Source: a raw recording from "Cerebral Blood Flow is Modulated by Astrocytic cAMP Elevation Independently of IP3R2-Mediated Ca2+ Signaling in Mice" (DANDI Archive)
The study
Astrocytes wrap the brain's blood vessels. The authors ask whether a rise in astrocyte cAMP changes vessel diameter, and whether this needs calcium release through IP3 receptor type 2. They express bPAC, a bacterial enzyme that makes cAMP under blue light, in mouse cortical astrocytes by AAV.

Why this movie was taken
It is one of a set of one-photon recordings in bPAC and control mice given blue-light pulses of different lengths. Here a male C57BL/6j bPAC mouse, 11 weeks, under ketamine-xylazine, gets a 200 ms pulse at 18.9 to 19.1 s; the even flash then is light leaking into the camera. Somatosensory cortex is seen from above. Left: Pink Flamindo fluorescence in astrocytes, which brightens as cAMP rises; vessels are dark and single cells are not resolved. Right: smoothed change from the first 18 s (mid-grey none, white +12%, black -12%). Blood volume, movement and bleaching also alter brightness; motion and bleaching are uncorrected. The clip is an excerpt (raw frames 231-830 of 1600), 0 to 119.2 s, four 5 Hz frames averaged into each 0.8 s frame, so the pulse is shorter than one frame. Scale not recorded; view may be rotated or mirrored.

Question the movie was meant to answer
Does the astrocyte cAMP signal change after a brief blue-light pulse, and if so where, when and in which direction?

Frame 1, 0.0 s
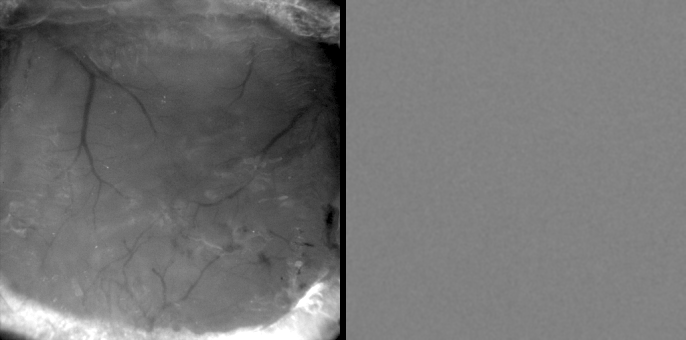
Astrocytes in the somatosensory cortex are at rest here, before the blue-light pulse at 18.9 s. Their fine processes fill the tissue between blood vessels and their endfeet sheathe the vessel walls, so they are placed to pass neural and metabolic signals to the vasculature. The branching pial vessels look dark because haemoglobin absorbs light and blood carries no sensor, while the diffuse glow between them is Pink Flamindo pooled from many unresolved astrocytes, plus some background.

Astrocyte cAMP normally rises when receptors such as β-adrenergic receptors activate adenylyl cyclase, and falls as phosphodiesterases break it down. bPAC bypasses the receptors: blue light makes it convert ATP to cAMP inside the cell. The pulse therefore tests whether 200 ms of enzyme activation raises cAMP measurably, and for how long. The wider study asks whether such a rise changes vessel diameter and needs IP3 receptor type 2 calcium release.

The change map is almost uniformly mid-grey, over cortex and vessels alike, so no region departs visibly from its baseline level. That is partly built in, since this frame belongs to the reference period, and it does not give absolute cAMP. Ketamine-xylazine probably keeps noradrenergic drive low, which would favour a quiet start.

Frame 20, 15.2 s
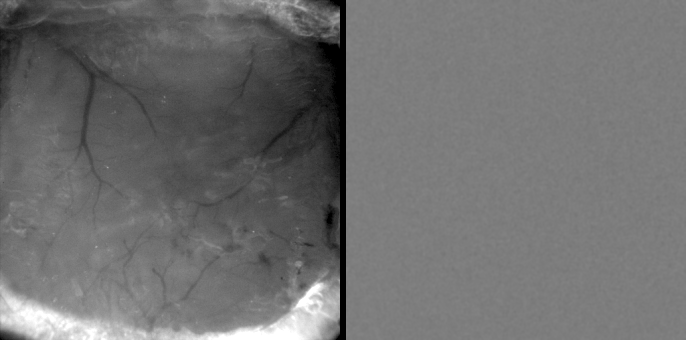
Astrocyte cAMP shows no resolved change through the 15 s before the pulse. The Pink Flamindo map stays featureless over both tissue and vessels, with no local patch or spreading wave, and the pial vessels keep the same course and no obvious change in calibre. A flat signal does not mean the pathway is idle: cyclases and phosphodiesterases are probably turning cAMP over at matched rates, so the pool holds steady.

The map does darken very slightly and evenly, by well under the size of the ±12% scale. Slow bleaching of the sensor is the likeliest cause, though a small fall in cAMP or a rise in blood volume cannot be excluded.

There is also no sign that the imaging light is progressively driving bPAC, which should brighten the sensor. A later sustained rise would therefore stand out against a quiet, faintly falling baseline.

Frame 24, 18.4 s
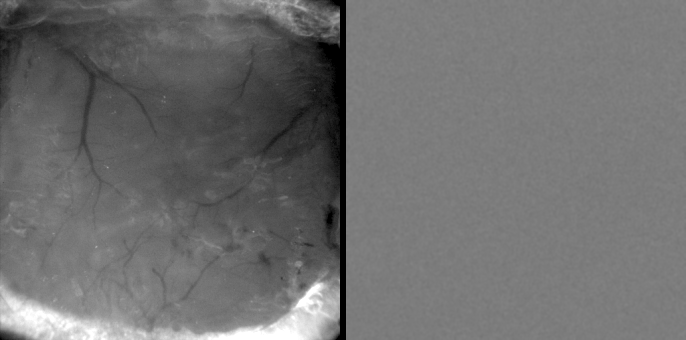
Astrocyte cAMP is still at its resting level, with no resolved change over these last seconds before the response to light. The Pink Flamindo map stays even over tissue and vessels. Its slight differences between frames are no larger than noise, and the even flash of the pulse is not visible yet, so this still reads as the unstimulated state. The pial vessels also keep their course and apparent calibre.

bPAC is presumably present but nearly inactive in the dark, and any small leak of cAMP is probably matched by phosphodiesterases. The flat signal cannot test that directly, because it reports change rather than the absolute cAMP pool. The very faint darkening noted earlier has not visibly grown, so it gives no sign of an accelerating fall. A steady bleaching drift too small to see over 3 s remains possible.

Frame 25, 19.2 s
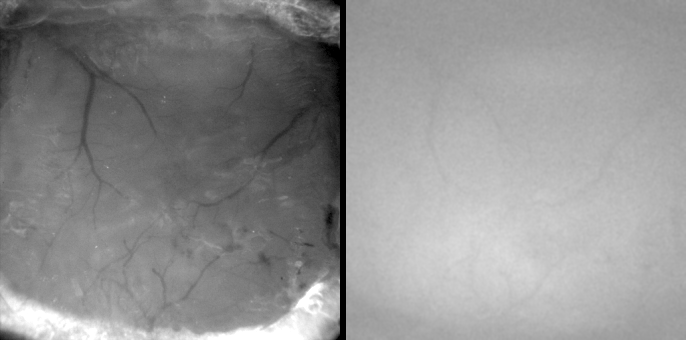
The blue pulse has now reached the cortex and should have switched on bPAC in the astrocytes, but this frame cannot show cleanly whether cAMP has begun to rise. The whole map jumps at once, by about 3% at the bright rim and nearly 8% around the fine branching vessels, with no starting point or spreading front. The frame very probably includes the flash. When a longer pulse first reached this same cortex in another recording, the leak around these vessels was only about 1.3 times that at the rim, so leaked light can account for most of the jump at the rim but probably only about half of it here. Early cAMP, or a brief direct effect of the light on the sensor, probably supplies the rest. Vessels stand out faintly because they brighten less, as haemoglobin absorbs light and blood carries no sensor, so this contrast does not locate cAMP in endfeet.

Underneath, blue light excites bPAC's flavin domain and activates its cyclase domain. In neurons, a cAMP-gated current driven by bPAC peaks about a second after a 50 ms flash and halves only some 10 s later [PMC8522238], so synthesis should continue well into the dark. A real sensor response should outlast the flash. The pial vessels show no clear change in calibre.

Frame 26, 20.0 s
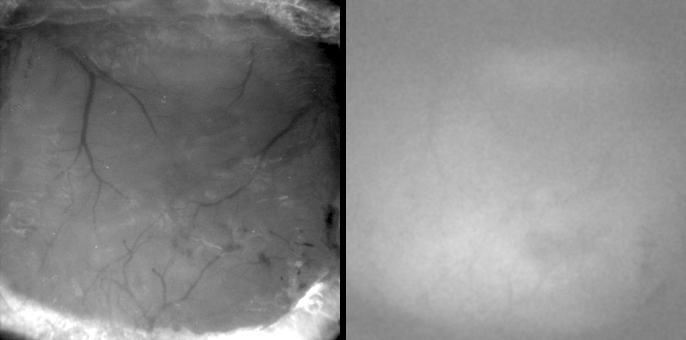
Astrocyte cAMP now appears to be rising, because the Pink Flamindo signal outlasts the flash. The pulse ended at 19.1 s, and the bright rim and outer cortex have fallen back toward baseline, yet much of the cortex stays several percent brighter. The increase is strongest around the fine branching vessels, at about 7%, and extends into neighbouring tissue, with a weaker separate patch of about 3% across the opposite side of the window. A small area beside the strongest zone responds less.

This pattern probably reflects where bPAC and sensor expression and blue light overlap, with cAMP made inside each lit cell rather than spreading from one source. Active bPAC is probably still outpacing phosphodiesterases.

Related mApple-based sensors can brighten under blue light alone, usually for less than a second or so [PMC11095934]. Control mice of this dataset, given longer 1 s and 3 s pulses, keep a residual of roughly 1-3% in the first second or so of darkness, which then fades within about 4 s. Part of this frame's excess could therefore be a direct light effect, and reduced blood volume could add signal. The pial vessels show no clear calibre change.

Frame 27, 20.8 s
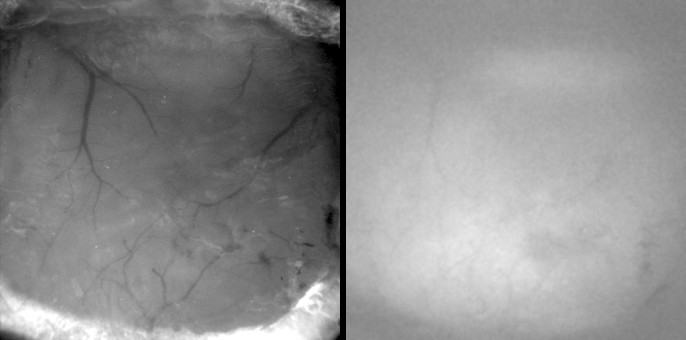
Astrocyte cAMP is still climbing in the dark, 1.7 s or more after the pulse ended. Pink Flamindo brightens further across much of the cortex, from about 7% to 8.5% around the fine branching vessels, while the outer rim stays much closer to baseline. Leaked light cannot explain a rise that grows after the light is off. Direct photoactivation of the sensor is also unlikely as the main cause: in the control mice, the residual after even longer pulses only decays.

bPAC's light-activated state probably persists and keeps converting ATP to cAMP faster than phosphodiesterases remove it; slow sensor binding may add delay. The pattern intensifies largely in place, with no travelling front, which fits production within many lit astrocytes at once. The nearby weak patch brightens at the same time but by a smaller amount, perhaps from lower expression or more overlying blood.

Pial vessels show as fainter-responding lines, as expected for sensor-free blood, without a clear calibre change.

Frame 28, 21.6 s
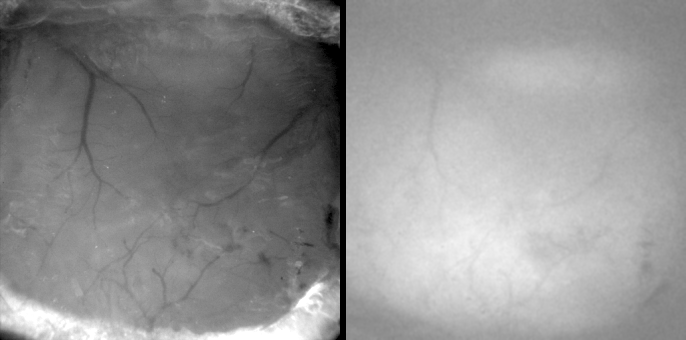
Astrocyte cAMP keeps building about 2.5 s after the pulse ended, so synthesis by bPAC probably still exceeds breakdown by phosphodiesterases. Pink Flamindo brightens again over most of the cortex, but by less than in the previous step, so the net rise is already slowing. The strongest zone, around the fine branching vessels, is now about 9-10% above baseline. The opposite patch and the tissue between also gain, each in place, which still favours synthesis within many cells over a spreading wave. The weak-responding area rises alongside but remains lower.

More pial vessels now stand out in the map, including both large branches, because they brighten less than the tissue around them. Sensor-free blood and non-responding background light over the vessels probably explain this. Early dilation would also add absorbing blood and darken these lines, but the vessels show no clear widening, so this contrast is not evidence of a vascular response.

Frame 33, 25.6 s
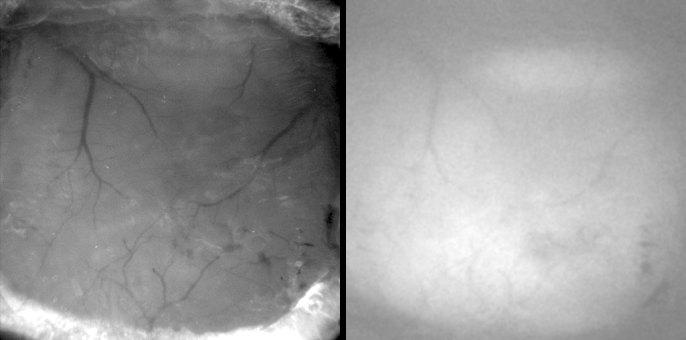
Astrocyte cAMP has almost stopped rising 6.5 s after the pulse. Pink Flamindo gained just under 1% over these 4 s, nearly all of it by 23.2 s, compared with the steep gain in the first 2.5 s, so synthesis by bPAC and breakdown by phosphodiesterases are probably close to balance. In neurons, a cAMP-gated current driven by bPAC halves in about 10 s after its peak [PMC8522238], and PKA activates the long forms of phosphodiesterase 4 [PMC4346272]; fading synthesis and faster breakdown could both contribute here. Sensor saturation could also flatten the rise, but weaker areas level off at the same time as the strongest zone, which argues against it as the only cause.

The strongest zone, the opposite patch, the tissue between and the weak patch all gain a similar 0.7-0.9%, so the bright area grows in place, without a moving front.

The largest pial vessel stands out because it gains about a tenth less than the tissue beside it, as expected for sensor-free blood under out-of-focus fluorescence. Vessel calibre shows no clear change.

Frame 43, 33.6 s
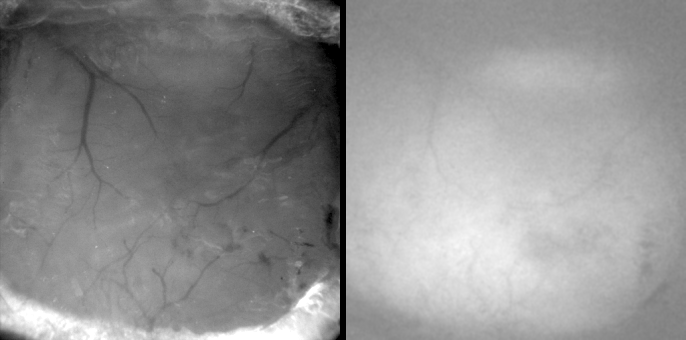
Astrocyte cAMP has passed its peak and is slowly falling by 14.5 s after the pulse, so phosphodiesterases now probably remove it slightly faster than bPAC makes it. Pink Flamindo holds nearly steady from about 23 to 30 s, then dims by roughly 1% in the opposite patch and the tissue between it and the strongest zone, and by slightly less in the strongest zone itself. That zone, around the fine branching vessels, stays bright, and the weak-responding area stays below its surroundings.

The decline is much slower than the rise and broadly keeps the same pattern, which fits bPAC's active state decaying while each cell clears its own cAMP. Slow sensor unbinding could delay it further. The weakly responding outer cortex also dims slightly, so bleaching or increased blood volume may contribute. A dilation large enough to add much blood should darken the pial vessels in the map, but their lines weaken instead, and their calibre shows no clear change.

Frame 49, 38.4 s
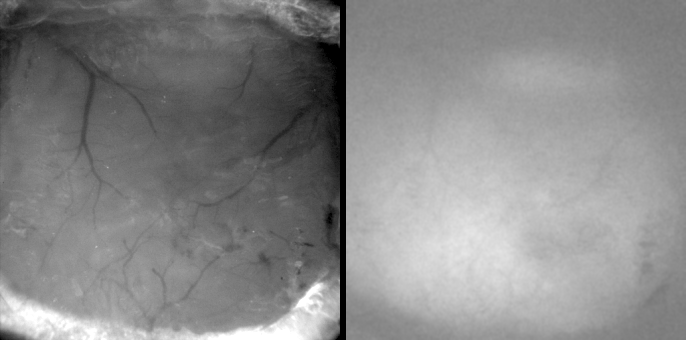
Astrocyte cAMP is now falling more clearly, about 19 s after the pulse, as breakdown by phosphodiesterases probably pulls further ahead of fading bPAC synthesis. Pink Flamindo dims gradually from frame to frame, by roughly 1.5% over 5 s, and the strongest zone around the fine branching vessels falls about as much as the opposite patch. Every clearly responding area still sits above its baseline, and the pattern fades in place without a retreating front, which fits local clearance in each cell.

Bleaching at the pre-pulse rate is too slow to explain this, since drift was barely visible over 15 s. However, the weakly responding outer cortex dims too, so a broad rise in absorbing blood volume could contribute. The pial vessels give no support for that: their lines weaken in the map in proportion to the surrounding tissue, and their calibre shows no clear change. Small arterioles and capillaries are not resolved well enough to exclude dilation.

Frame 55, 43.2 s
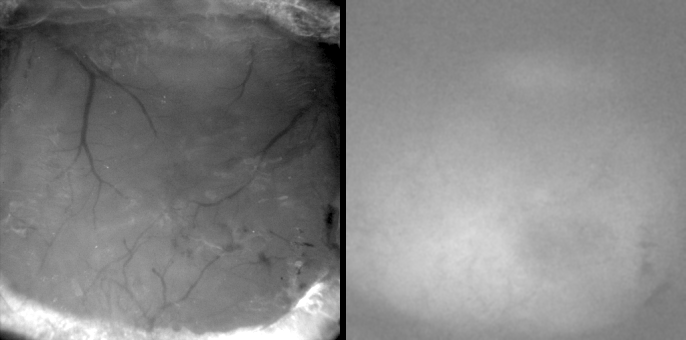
Astrocyte cAMP keeps draining about 24 s after the pulse, as phosphodiesterases probably still outpace what remains of bPAC's synthesis. Pink Flamindo dims by roughly another 1% over 5 s, at a fairly steady pace with no abrupt switch-off. The opposite patch and the tissue between it and the strongest zone have lost much of their gain, while the zone around the fine branching vessels remains well above baseline. The bright area therefore looks smaller, but this needs no retreating front: a similar fall everywhere brings the weaker responders near baseline first.

The weak-responding area is now resolving into a smooth oval. Its shortfall against the tissue around it has grown from about 0.4% at 20.8 s to 0.8%, although everything is fading, so the signal inside it is being lost sooner. A fixed veil of blood or weak sensor expression would make the response smaller, but not shorter. Faster breakdown, less cAMP made per cell, or a local rise in blood volume could do it.

The outer cortex is almost back to baseline, so a small shared loss from bleaching or added blood volume may still contribute. The pial vessels show no clear calibre change.

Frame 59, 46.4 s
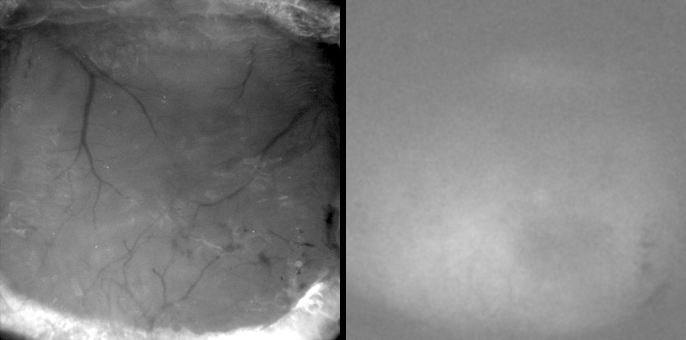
Astrocyte cAMP goes on falling about 27 s after the pulse, as clearance by phosphodiesterases probably still exceeds the synthesis left in bPAC. Pink Flamindo dims by roughly another 1% over these 3 s, without a sudden step or rebound. The zone around the fine branching vessels remains the brightest, with more than half of its peak gain, while the opposite patch keeps no more than about a third and is only faintly above baseline.

The fall is of similar size in strong and weak areas, so the weak ones lose a larger share. That does not fit one simple rate at which every cell clears a fixed fraction of its cAMP. Where more cAMP was made, phosphodiesterases or the sensor may be partly saturated, which would keep the signal up for longer; phosphodiesterase activity may also differ between regions. The oval weak responder has likewise lost a larger share than the cortex around it. By now little bPAC should still be active, so breakdown and sensor unbinding may increasingly set the pace.

The outer cortex dims slightly too, so bleaching or added blood volume may still contribute. The pial vessels keep their apparent calibre.

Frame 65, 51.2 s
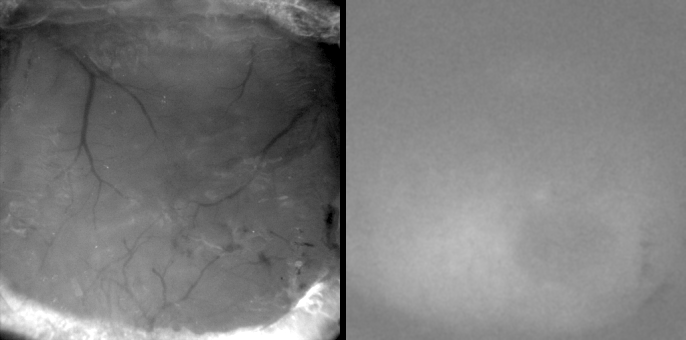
Astrocyte cAMP is still draining 32 s after the pulse, with phosphodiesterases probably outpacing any synthesis left in bPAC. Pink Flamindo dims by about another 1% over 5 s, slowly and without a step or rebound. The opposite patch has almost merged into its surroundings, close to baseline, while the zone around the fine branching vessels keeps a gain of nearly 5%, about half its peak. Cells there lose signal more slowly even as a share of their own peak, so a higher starting level alone, cleared at one common fractional rate, would not explain it.

The weak-responding area is down to about 2% and shows as a distinct, sharply bordered oval. It fades faster than the cortex on both sides, including a stretch whose peak response was lower than its own. The early weak patch sits within this oval but was smaller and irregular, so two things may overlap here: an area that responded less, and a larger one whose signal ends sooner. A difference in bPAC dose, phosphodiesterase activity or local blood volume could define the larger one. A small spot at its edge stays slightly brighter, but it flickers and could come from slight movement of a bright structure.

The pial vessels show no clear calibre change, and bleaching may still contribute to the shared dimming.

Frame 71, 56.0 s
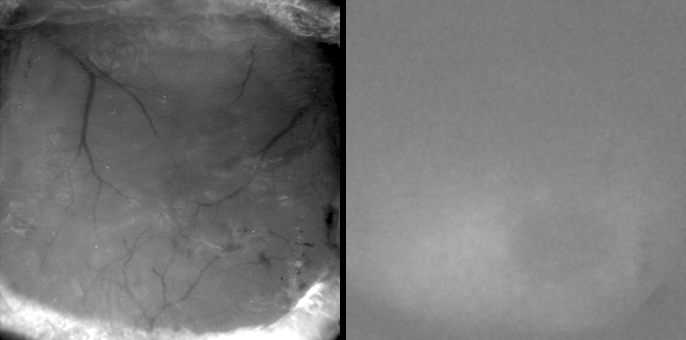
Astrocyte cAMP is approaching its resting level across most of the cortex 37 s after the pulse, with a clear excess left mainly around the fine branching vessels. Pink Flamindo there dims by about 1.4% over these 5 s and stays about 3% above baseline, so this zone has lost roughly two thirds of its peak gain. The opposite patch can no longer be told from its surroundings. The oval weak responder stands out less, mostly because the tissue around it is dimming, and the small spot at its edge fades too.

With bPAC probably almost inactive, phosphodiesterases are likely draining what remains. The strongest zone has been losing a nearly constant 0.2-0.4% per second since about 34 s, although its gain has shrunk threefold. Simple exponential clearance read by a linear sensor would slow down, so partly saturated phosphodiesterases or a partly saturated sensor may be straightening the fall.

Baseline brightness is not proof of resting cAMP: if bleaching has lowered the sensor signal, areas that look recovered may still hold a slight excess, while added blood volume could mask one too. The pial vessels show no clear calibre change.

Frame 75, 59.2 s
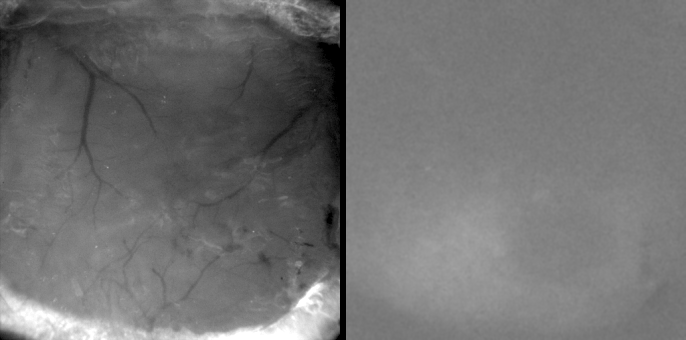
Astrocyte cAMP is still falling 40 s after the pulse, and the excess that remains lies mainly around the fine branching vessels. Pink Flamindo there dims by about 1.2% over these 3 s, leaving roughly 2% above baseline and a softer border with the oval weak responder. Cortex far from the zone dims by about 0.4-0.6% in the same time, so part of the loss is shared across the window. The pattern fades in place, so this still looks like local clearance by phosphodiesterases rather than cAMP moving between regions.

A 200 ms pulse has therefore produced a sensor response that outlasts it by at least 40 s. bPAC's lingering activity probably set the early part, and clearance and sensor unbinding the tail.

Cortex farthest from the strongest zone now sits almost 1% below baseline. Bleaching is the likeliest reason, though added blood volume or a small undershoot in cAMP cannot be excluded, and such an offset would make the remaining excess look smaller than it is. The pial vessels show no clear calibre change.

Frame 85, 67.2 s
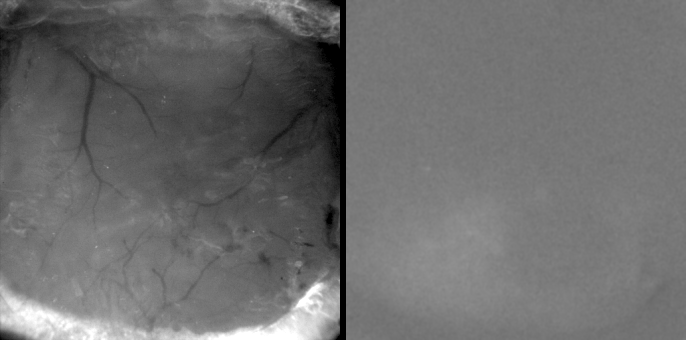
Astrocytes around the fine branching vessels have cleared most of their extra cAMP by 48 s after the pulse. Pink Flamindo there dims gradually by roughly another 1% over these 8 s, to about 1% above baseline. The oval weak responder now nearly blends into its surroundings, because the stronger zone beside it is fading rather than because its own signal is rising.

Cortex farthest from that zone darkens only very slightly over the same interval. The shrinking difference between the two is useful: bleaching or added blood volume shared across the window would dim both, so the larger local loss is better explained by phosphodiesterases draining the remaining cAMP, perhaps slowed by sensor unbinding.

Since the far cortex is slightly below baseline, probably from bleaching, the zone's true excess may be nearer 2%, so recovery is not yet complete. The pial vessels show no clear calibre change.

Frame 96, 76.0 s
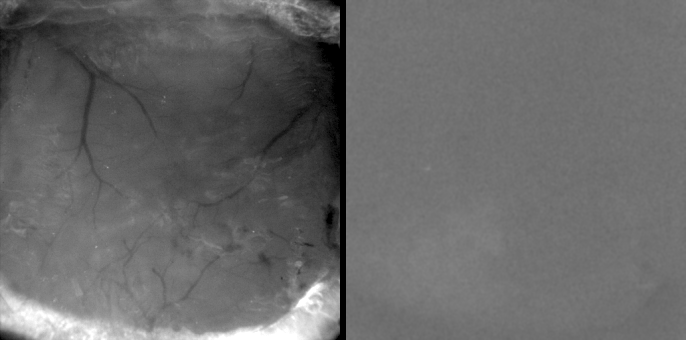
Astrocytes around the fine branching vessels have nearly cleared the cAMP made after the pulse, now 57 s behind us. Pink Flamindo there dims gradually by a little over 1% across these 9 s and has slipped just below its pre-pulse level, with only a faint excess over the surrounding cortex. The oval weak responder is now barely distinguishable from that cortex. The zone fades in place, without a step or rebound, so phosphodiesterases are probably finishing local clearance, with bPAC most likely back in its dark state.

The far cortex lies further below baseline, by about 1.5%. Control mice drift down by a similar amount without any cAMP response, so bleaching is the likely reason, and crossing the pre-pulse level does not prove full recovery in the strongest zone. The remaining contrast between the two suggests that a small cAMP excess, a little under 1% in sensor signal, persists there, although uneven bleaching or added blood volume could produce a difference this small. The pial vessels show no clear calibre change.

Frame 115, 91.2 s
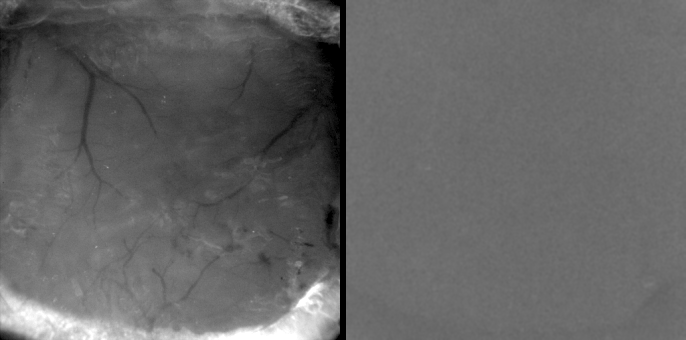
Astrocytes around the fine branching vessels have now lost their resolved cAMP excess, about 72 s after the pulse. The faint Pink Flamindo gain there fades in place, mostly by about 86 s, and by 91 s neither this zone nor the oval weak responder stands out from the surrounding cortex. Phosphodiesterases have probably brought cAMP back to where breakdown matches resting synthesis, with sensor unbinding perhaps slowing the last part.

The whole map is now almost even but roughly 1-2% below its pre-pulse level. PKA-boosted phosphodiesterases could in principle push cAMP below rest, but that should be deepest where cAMP rose most, and no such dark patch appears. Shared bleaching is therefore likelier, though a broad rise in blood volume cannot be excluded. The even map shows that regional differences have gone; it cannot prove that absolute cAMP is back at rest. The pial vessels show no clear calibre change.

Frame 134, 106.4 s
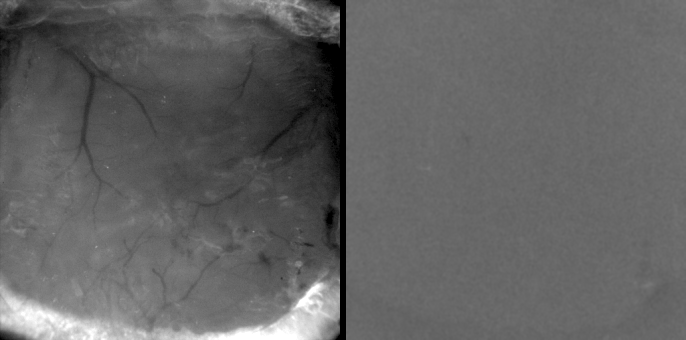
Astrocyte cAMP shows no new resolved change between 72 and 87 s after the pulse, so the cells have probably settled where resting synthesis and phosphodiesterase breakdown match. The Pink Flamindo map stays almost even, with no rebound, second rise or local patch around the fine branching vessels, which gives no sign of bPAC reactivating under the imaging light.

The whole map darkens only very slightly, by perhaps a few tenths of a percent. The bright rim, which barely joined the cAMP response, lies at least as far below its pre-pulse level as the cortex. That strengthens bleaching or a slow drift in illumination over a cAMP undershoot, although a small undershoot or extra blood volume in the cortex could still be hidden beneath it.

A tiny bright spot and a tiny dark one stay fixed and do not spread, so slight tissue movement is likelier than a cAMP event in single cells. The pial vessels show no clear calibre change.

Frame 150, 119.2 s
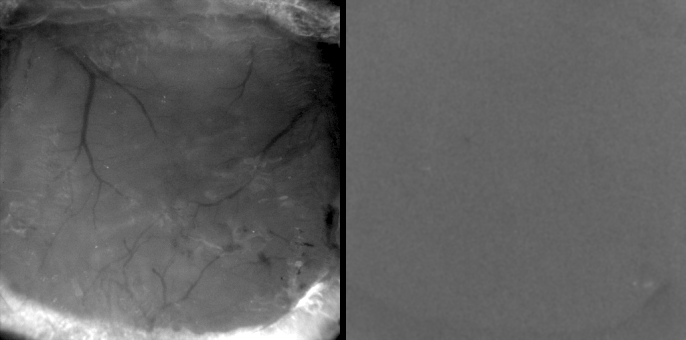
Astrocyte cAMP stays without a resolved change to the end of the clip, 100 s after the pulse, so the single 200 ms of light has left no visible lasting or recurring response. The Pink Flamindo map remains even, about 2.5% below its pre-pulse level, with no new patch where the response was strongest. Its slight further darkening is barely larger than the flicker between frames and includes the bright rim. Control mice drift down by some 1.5-2% over the same time, so bleaching or illumination drift still explains it best. Tiny spots beside the rim stay fixed on structures already bright at rest, which points to slight movement.

Across the movie, the signal rose within seconds, mainly around the fine branching vessels, stayed near its maximum from about 4 to 11 s after the pulse, and faded over roughly a minute. That fits brief synthesis by bPAC followed by phosphodiesterase clearance. Two control mice given longer pulses showed no such rise once the first few seconds had passed, so a light effect on the sensor cannot account for it, though blood volume may still shape it. The pial vessels show no clear calibre change, but small dilations or changes in unresolved arterioles could be missed.

